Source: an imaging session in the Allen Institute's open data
# A visual cortex neuron that fires when its inputs dip and surge together

The neuron described here did most of its firing when the mouse was doing nothing. During long rests in front of a blank screen, glutamate arrived on its dendrites in waves shared across branches. The cell tended to fire at the front of a wave, especially one that followed a brief lull. About ten seconds before the mouse ran, as it began to fidget, the waves died away and firing dropped sixfold. Both stayed low for about twenty seconds after the run. In those periods around a run, the visible synapses went on delivering roughly 86% of their usual glutamate. They had mainly stopped delivering it together.

This is one cell in one mouse over 18 minutes. Its value is that input and output were seen at the same time, synapse by synapse.

## The cell and the experiment

A cortical pyramidal neuron receives thousands of excitatory synapses, most of them on dendritic spines. Each releases glutamate when its own axon fires, and one alone is usually too weak to cause a spike. The cell's output therefore depends on how much glutamate arrives, how tightly it is bunched in time, and how much inhibition opposes it. An electrode in the cell body records the combined result but cannot tell which synapses contributed.

This neuron carried two fluorescent sensors. A green one on its surface, iGluSnFR4s, reported arriving glutamate. From other work, this sensor can detect the release of a single vesicle and fades in about 150 ms (Aggarwal and colleagues, 2025, Nature Methods). A red one, RCaMP3, reported the calcium that enters when the cell fires. The cell body lay about 90 µm deep in the visual cortex of a year-old male mouse. That depth and its spiny dendrites suggest a pyramidal cell at the very top of layer 2/3.

A two-photon microscope followed two planes about 100 times a second. One held the cell body and three nearby stretches of dendrite. The other, 37 µm higher, held three more stretches, called the upper dendrites here. Together they gave 59 clear release sites, 45 upper and 14 lower. I call these synapses, although a site may contain more than one. Glutamate is given either as the brightness of whole dendrites or as release, the summed size of the brief flashes at single synapses. Detected release faded by about 44% over the session, probably as the sensor bleached, and comparisons between states allow for this.

The mouse was head-fixed on a wheel, with no task or reward. It ran nine times, for 5 to 38 s each, making up 19% of the session.

## Firing falls before a run and recovers long after it

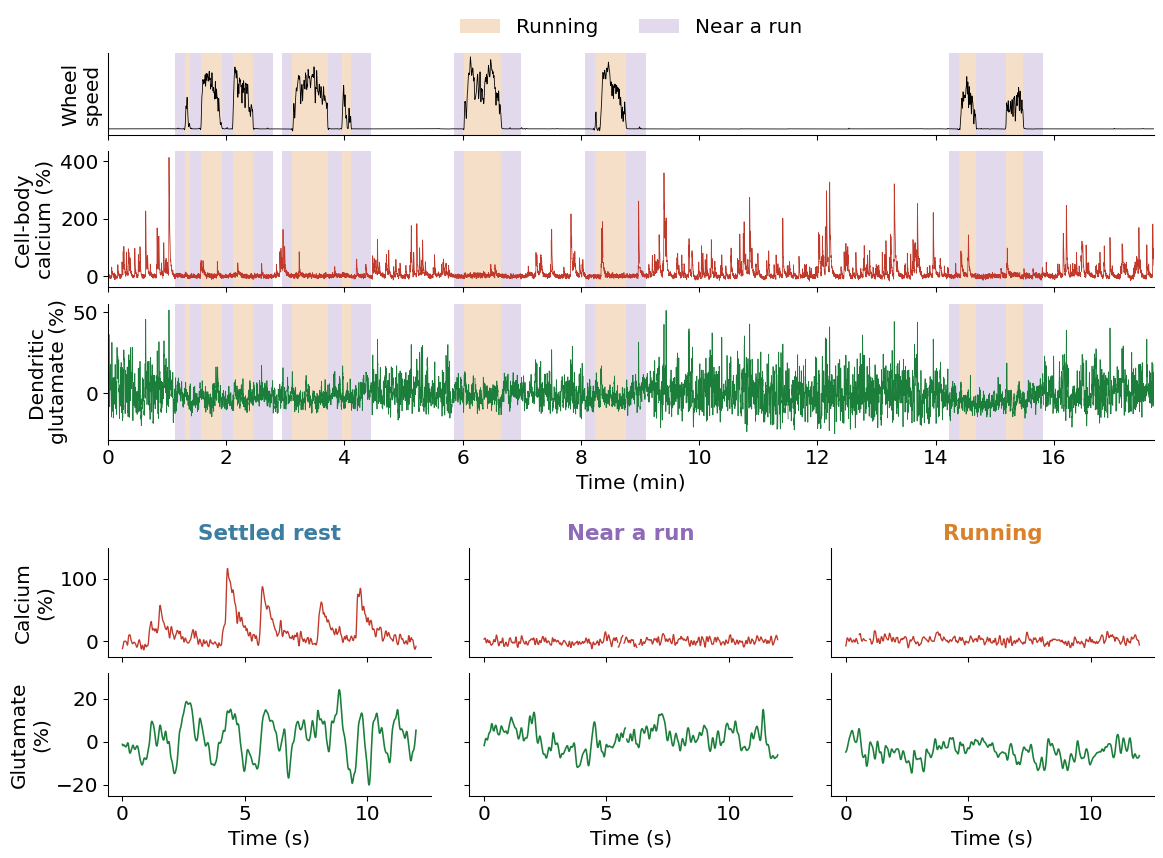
The figure shows the whole session, with 12-second excerpts below. The neuron produced 295 firing events, each a sharp calcium jump that probably marks a spike or a short burst. They were distributed very unevenly over three conditions. One is running. The second, "near a run", covers the 10 s before and the 20 s after each bout. The third, "settled rest", is everything else.

In settled rest the cell fired 0.42 events per second (267 events in 641 s). During running it fired 0.073 per second (14 in 191 s). Near a run it fired 0.066 per second (14 in 212 s), no more than during running itself. None of 2,000 random time shifts of firing against behaviour produced drops this large. Slow drift does not explain them either. All six stretches of settled rest, from the first minute to the last, gave between 0.34 and 0.44 events per second.

Locomotion was not needed for the suppression. The mouse often fidgeted near a run, but even with the wheel nearly still the cell fired only 0.08 events per second there, against 0.43 in equally still settled rest. With no detectable wheel movement at all, the rates were 0.18 (only seven events) and 0.47. Nor were spikes being lost to image blur, since the few small events during running were at least as large as those at rest.

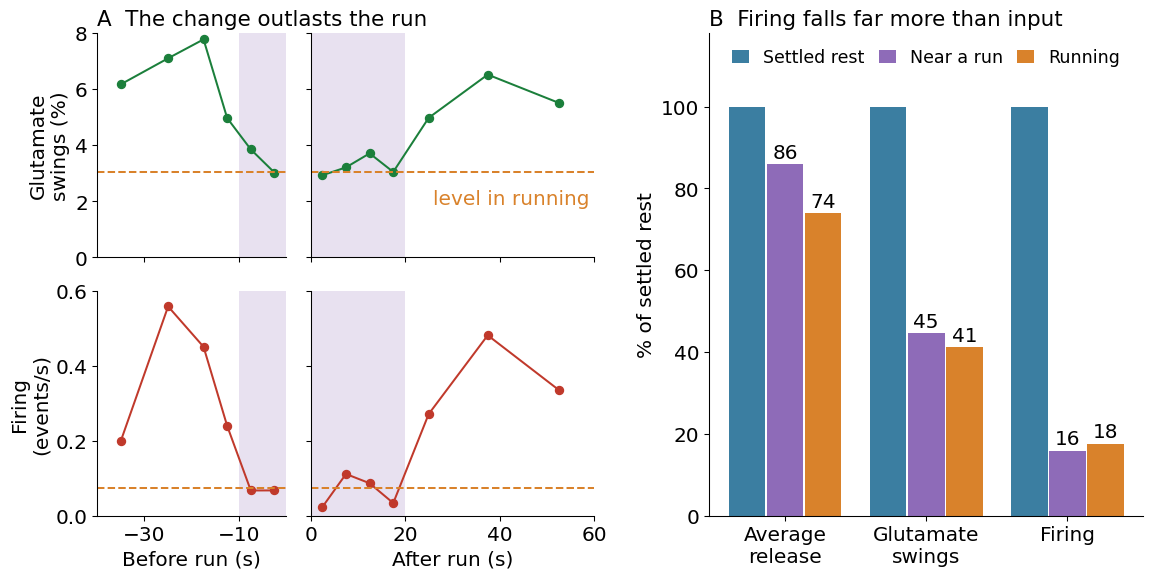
Panel A shows that the slow swings in dendritic glutamate followed the same schedule as firing. Before the five runs that followed a long pause, they shrank 10 to 15 s ahead, at about the time the mouse began to fidget. After the four bouts that were followed by a long rest, they took 10 to 34 s to return. I chose the limits of "near a run" from this time course, so they describe this session and are not an independent prediction.

The likely cause is arousal. In other mice, cholinergic and noradrenergic axons in cortex become active before walking begins. The cholinergic activity then decays slowly after walking ends, along with the size of the pupil (Reimer and colleagues, 2016, Nature Communications). That slow tail resembles the one seen here. No pupil measurement was available, so the link is an inference. Suppression is also not the rule for visual cortex, where running raises spontaneous firing in some neurons and lowers it in others (summarised by Shimaoka and colleagues, 2018, Cell Reports).

## The inputs lose more synchrony than volume

Panel B compares the changes in input and output. Near a run, total release was 14% below its level in settled rest (95% interval 8 to 20%), while firing was 84% lower. During running, release was 26% lower (20 to 33%) and firing 82% lower. With the moments around firing left out, the losses of release were smaller still, about 8% and 20%. Ten busy synapses supplied nearly two-thirds of the total. The median synapse lost somewhat more than the total did, about a fifth near a run and a third in running.

The timing of the input changed much more. In settled rest, the glutamate signal of the upper dendrites swung by 7.4% of its mean (the standard deviation between 0.5 and 3 Hz). It swung by 3.3% near a run and 3.0% in running, figures that include measurement noise. The large surges of rest lasted about 450 ms and came irregularly, typically 1.3 s apart. Upper and lower dendrites rose and fell together, with a correlation of 0.58 and no more than about 10 ms between them. That correlation was 0.15 near a run and 0.14 in running.

For any two synapses the shared part was tiny. Pairs on different branches correlated at 0.028 in settled rest, 0.003 near a run and 0.001 in running. Noise makes these values underestimates. But when thousands of inputs are summed, their independent fluctuations largely cancel while their shared ones add. A faint agreement between axons can thus become a large wave in the cell that receives them.

The waves were not simply the cell's own calcium signal leaking into the green image. Away from firing events, they were still twice as large in settled rest as in running. Brain movement is also an unlikely source, because the brain moved most during running, when the waves were smallest.

The probable mechanism is that this neuron's average input leaves it below threshold, so that it needs peaks to fire. When arousal flattens the peaks, it falls nearly silent. Electrode recordings in motor cortex have shown something similar: reduced voltage fluctuations during movement lower the firing of some neurons (Schiemann and colleagues, 2015, Cell Reports).

Two observations limit this reading. Within settled rest, five-second periods with larger swings between firing events did not reliably contain more firing (rank correlation 0.09). In one short rest, firing recovered while the swings were still small. The waves mark the state in which the cell fires, but they do not set its rate in a simple way. Inhibition, which neither sensor reports, could do part of the silencing, and so could a steep threshold acting on the modest loss of input.

## Output comes in steps and reaches the dendrites

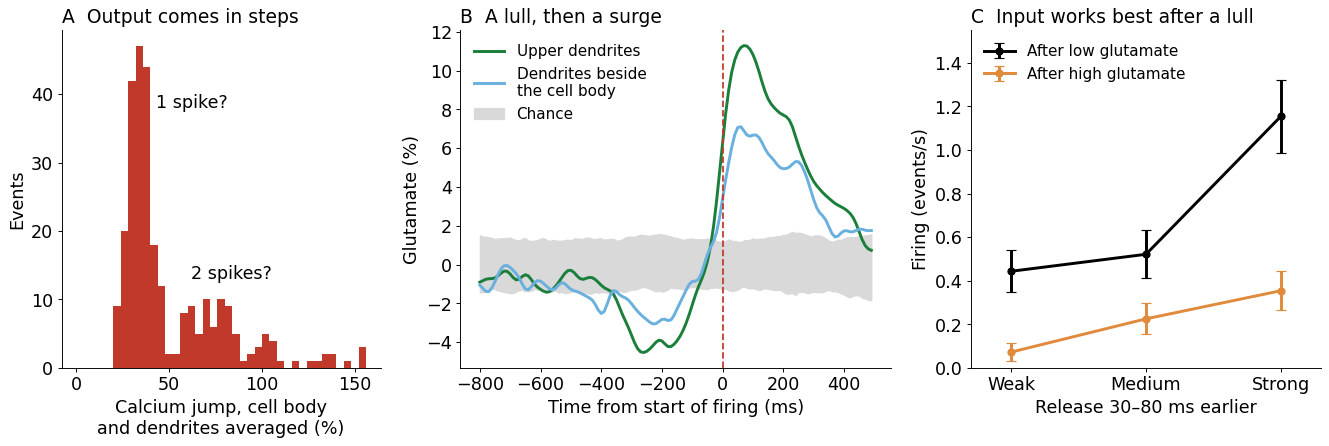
The calcium jumps fell into size classes (panel A, which omits the ten largest). In the cell body, 194 events brightened the sensor by about 38%, 65 by about 76%, and 36 by more. The doubling suggests single spikes, pairs and longer bursts, though no electrode confirmed this.

Even the smallest class reached the upper dendrites. Of 290 events detectable in the cell body alone, 289 appeared there too, and their sizes in the two places correlated at 0.96. Conversely, only 2 of 285 events detected in the upper dendrites lacked a clear partner in the cell body. The smallest events fell to half their height in about 230 ms in the dendrites and 310 ms in the cell body. This is the pattern expected from spikes that start near the cell body and travel back into the tree, so that synapses there are told of nearly every output. Events confined to a spine or a short stretch of branch could have been missed.

Recent firing did not seem to tire the cell. At rest, 42% of events that came within 1.5 s of another were of the larger classes, against 20% of those that followed more than 4 s of silence (p = 0.009). The smallest step was about the same size in both cases, which argues against the sensor exaggerating closely spaced events. Runs of strong network activity are a plausible cause.

## A lull in glutamate comes before firing

The least expected result is what happened a quarter of a second before the cell fired. On average, glutamate went down (panel B). This was measured over 167 events in settled rest that each followed at least a second of silence. From 350 to 150 ms before firing, glutamate on the upper dendrites was 3.8% lower than at comparable nearby moments, about six times the variation expected by chance. The deepest point came about 260 ms before firing. The synapses did not fall silent, but their release dipped by about a fifth. The separately imaged lower dendrites showed the same lull, at about 2%, and it appeared at 52 of the 59 synapses. On the upper dendrites it was faint in the first half of the session (1.8%) and clear in the second (4.6%), which held the longest rest.

A surge followed. Between 80 and 30 ms before firing, release was 1.4 to 1.6 times its usual level. Dendritic glutamate peaked about 70 ms after firing began, 11% above normal. The height of that peak is uncertain, because some light from the calcium sensor enters the glutamate image. Such a leak cannot produce the earlier lull, which persisted whether the leak was ignored or deliberately overcorrected.

The lull was more than the trough that precedes any wave. Surges in general followed a dip less than half as deep for their size. The lull also carried information of its own (panel C, with bars showing counting error). When release was in its strongest third and followed low glutamate, the cell fired at 1.16 events per second. When equally strong release followed high glutamate, it fired at 0.35 per second. These rates rest on 48 and 16 events. For the same visible release, firing was thus about three times as likely after a lull.

Several mechanisms could do this. Sodium channels recover from inactivation when a cell is less depolarised, which lowers its threshold and favours sudden input (Platkiewicz and Brette, 2011, PLoS Computational Biology). A lull in the network might also quieten inhibitory neurons, letting the next wave of excitation arrive before inhibition catches up. Or a lull might simply announce a sharper surge at the thousands of synapses that were out of view. My guess is that the drop in inhibition matters most, but this recording cannot separate the three.

No visible synapse stood out as a trigger. Release at one synapse distinguished a moment just before firing from an ordinary moment 51% of the time, where 50% is chance. Ten synapses reached 57%, and all 59 reached 67%. Giving each synapse its own weight did no better on held-out periods than counting all equally. These scores are generous, because the estimate of release borrows from the surge that follows. Judged only from light recorded before firing, all 59 synapses reached about 55%, and adding the preceding lull raised this to 64%. Only a third of the large surges came with firing. These synapses seem to be a small sample of a broad crowd that drives the cell.

## Running quietens some synapses and spares others

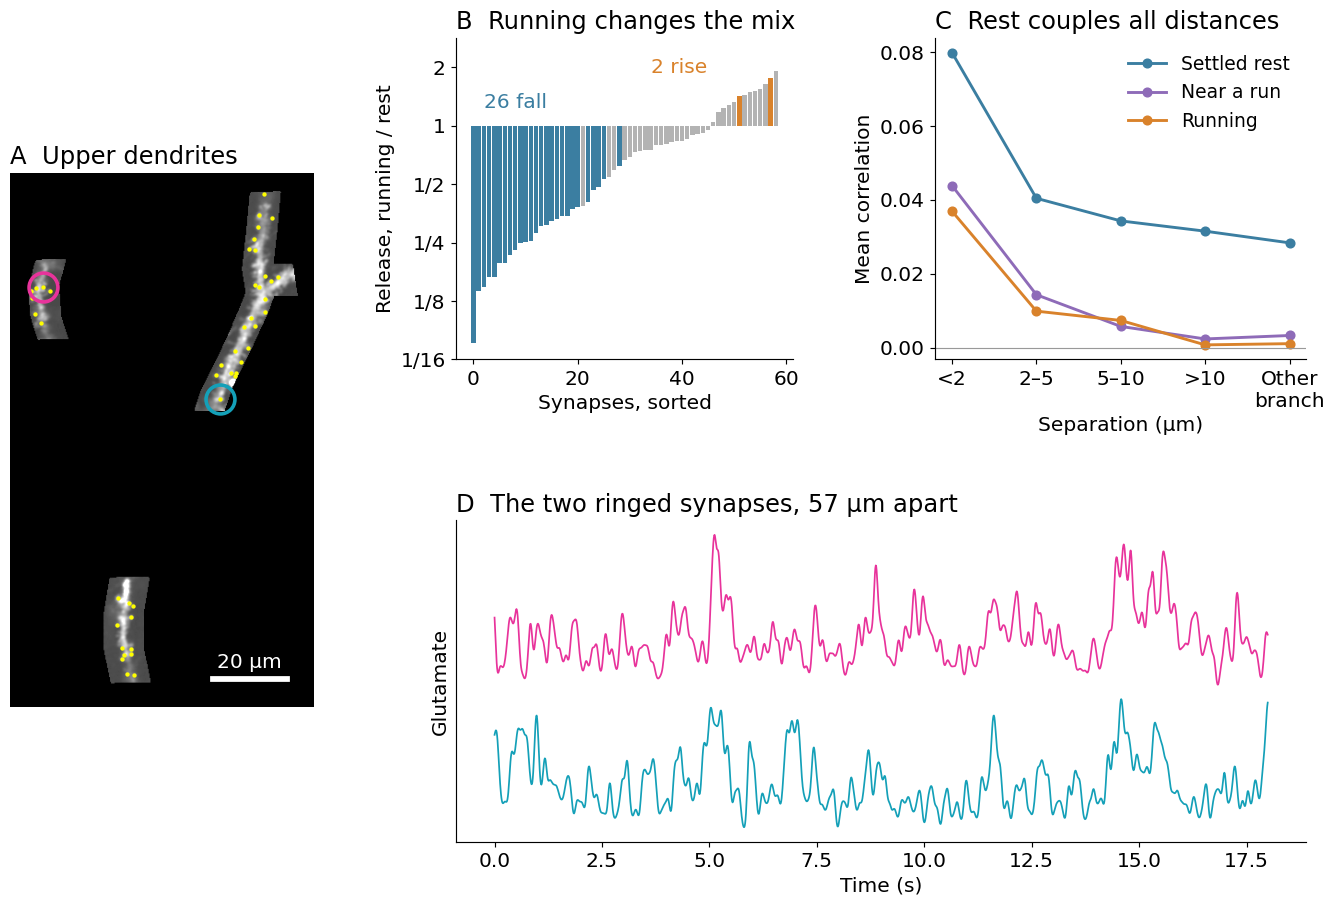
The modest fall in total release hid large differences between synapses (panel A shows the upper ones as dots, and panel B shows the change at all 59). During running, 26 synapses released significantly less, typically 30% of their resting amount. Their flashes became much rarer but only slightly smaller, as expected if their axons fired less. Two synapses released significantly more, which is no more than chance would give. These differences were fairly stable, correlating at 0.68 between the first six bouts and the last three.

The mixture of active synapses therefore said more about behaviour than the total did. From one second of held-out activity, total release identified running versus settled rest with 63% accuracy. The pattern across all 59 synapses reached 78%, where chance is 50% and time-shifted controls rarely exceeded 57%. One synapse gave 53% on average, ten gave 63% and twenty gave 68%. A slight shift of focus during running may account for part of the pattern. Sites that lost more release also dimmed more in red (rank correlation 0.49), and red brightness alone identified running with 66% accuracy.

Depth may matter. The median synapse near the cell body kept 38% of its resting release during running, whereas the median upper synapse kept 75% (p = 0.004, treating synapses as independent). One guess is that the lower dendrites listen more to local neurons that, like this one, go quiet with arousal, while the upper ones receive more long-range input. With only 14 lower synapses on three branches, this could equally be a difference between individual branches. It could also be partly optical, since the lower sites dimmed more in red during running (8% against 2%).

## Neighbours share little, but one distant pair shares a lot

Position along a branch had little effect on which synapses were active together (panel C). In settled rest, pairs 2 to 5 µm apart correlated at 0.040, pairs more than 10 µm apart at 0.032, and pairs on different branches at 0.028. The small advantage at 2 to 5 µm was borderline (p = 0.07 in rest, 0.04 over the whole session). Only pairs closer than 2 µm stood out, at 0.08, and at that range shared light or spreading glutamate could be responsible. Neighbours were no more alike than distant synapses in their response to running. Rest raised correlations by a similar amount at every distance, as expected if the waves come from the surrounding network as a whole.

One pair broke the pattern. Two synapses on separate stretches of dendrite, 57 µm apart, correlated at 0.42 (ringed in panel A, traces in panel D). One of them is a patch about 2 µm wide that may hold several contacts. Among the 1,635 pairs more than 5 µm apart or in different planes, the next highest value was 0.11. The pair's release coincided to within about 10 ms on average. Unlike the general synchrony, their coupling ignored the animal's state: it was 0.41 in settled rest, 0.42 near a run and 0.44 in running. It largely survived allowing for brain movement and the shared waves (0.37). The two sites did not share their fast noise or, between firing events, their red signal, which argues against an optical artefact.

The simplest explanation is a single axon that contacts this neuron on two branches, although two tightly coupled presynaptic cells would look similar. If so, the most closely related inputs seen on this cell were related through their source, while lying far apart on its dendrites.

## What this cell suggests

In this session, one neuron moved between two regimes. In settled rest, weakly coordinated inputs summed into lulls and surges, and the cell fired preferentially where a lull gave way to a surge. Around running, most of the glutamate still arrived, from a somewhat different mix of synapses, but it arrived more evenly and the cell seldom answered. One possible benefit is a quiet background against which visual input would stand out when the animal is alert. That remains a guess, because the mouse was shown only a blank screen during the recording.

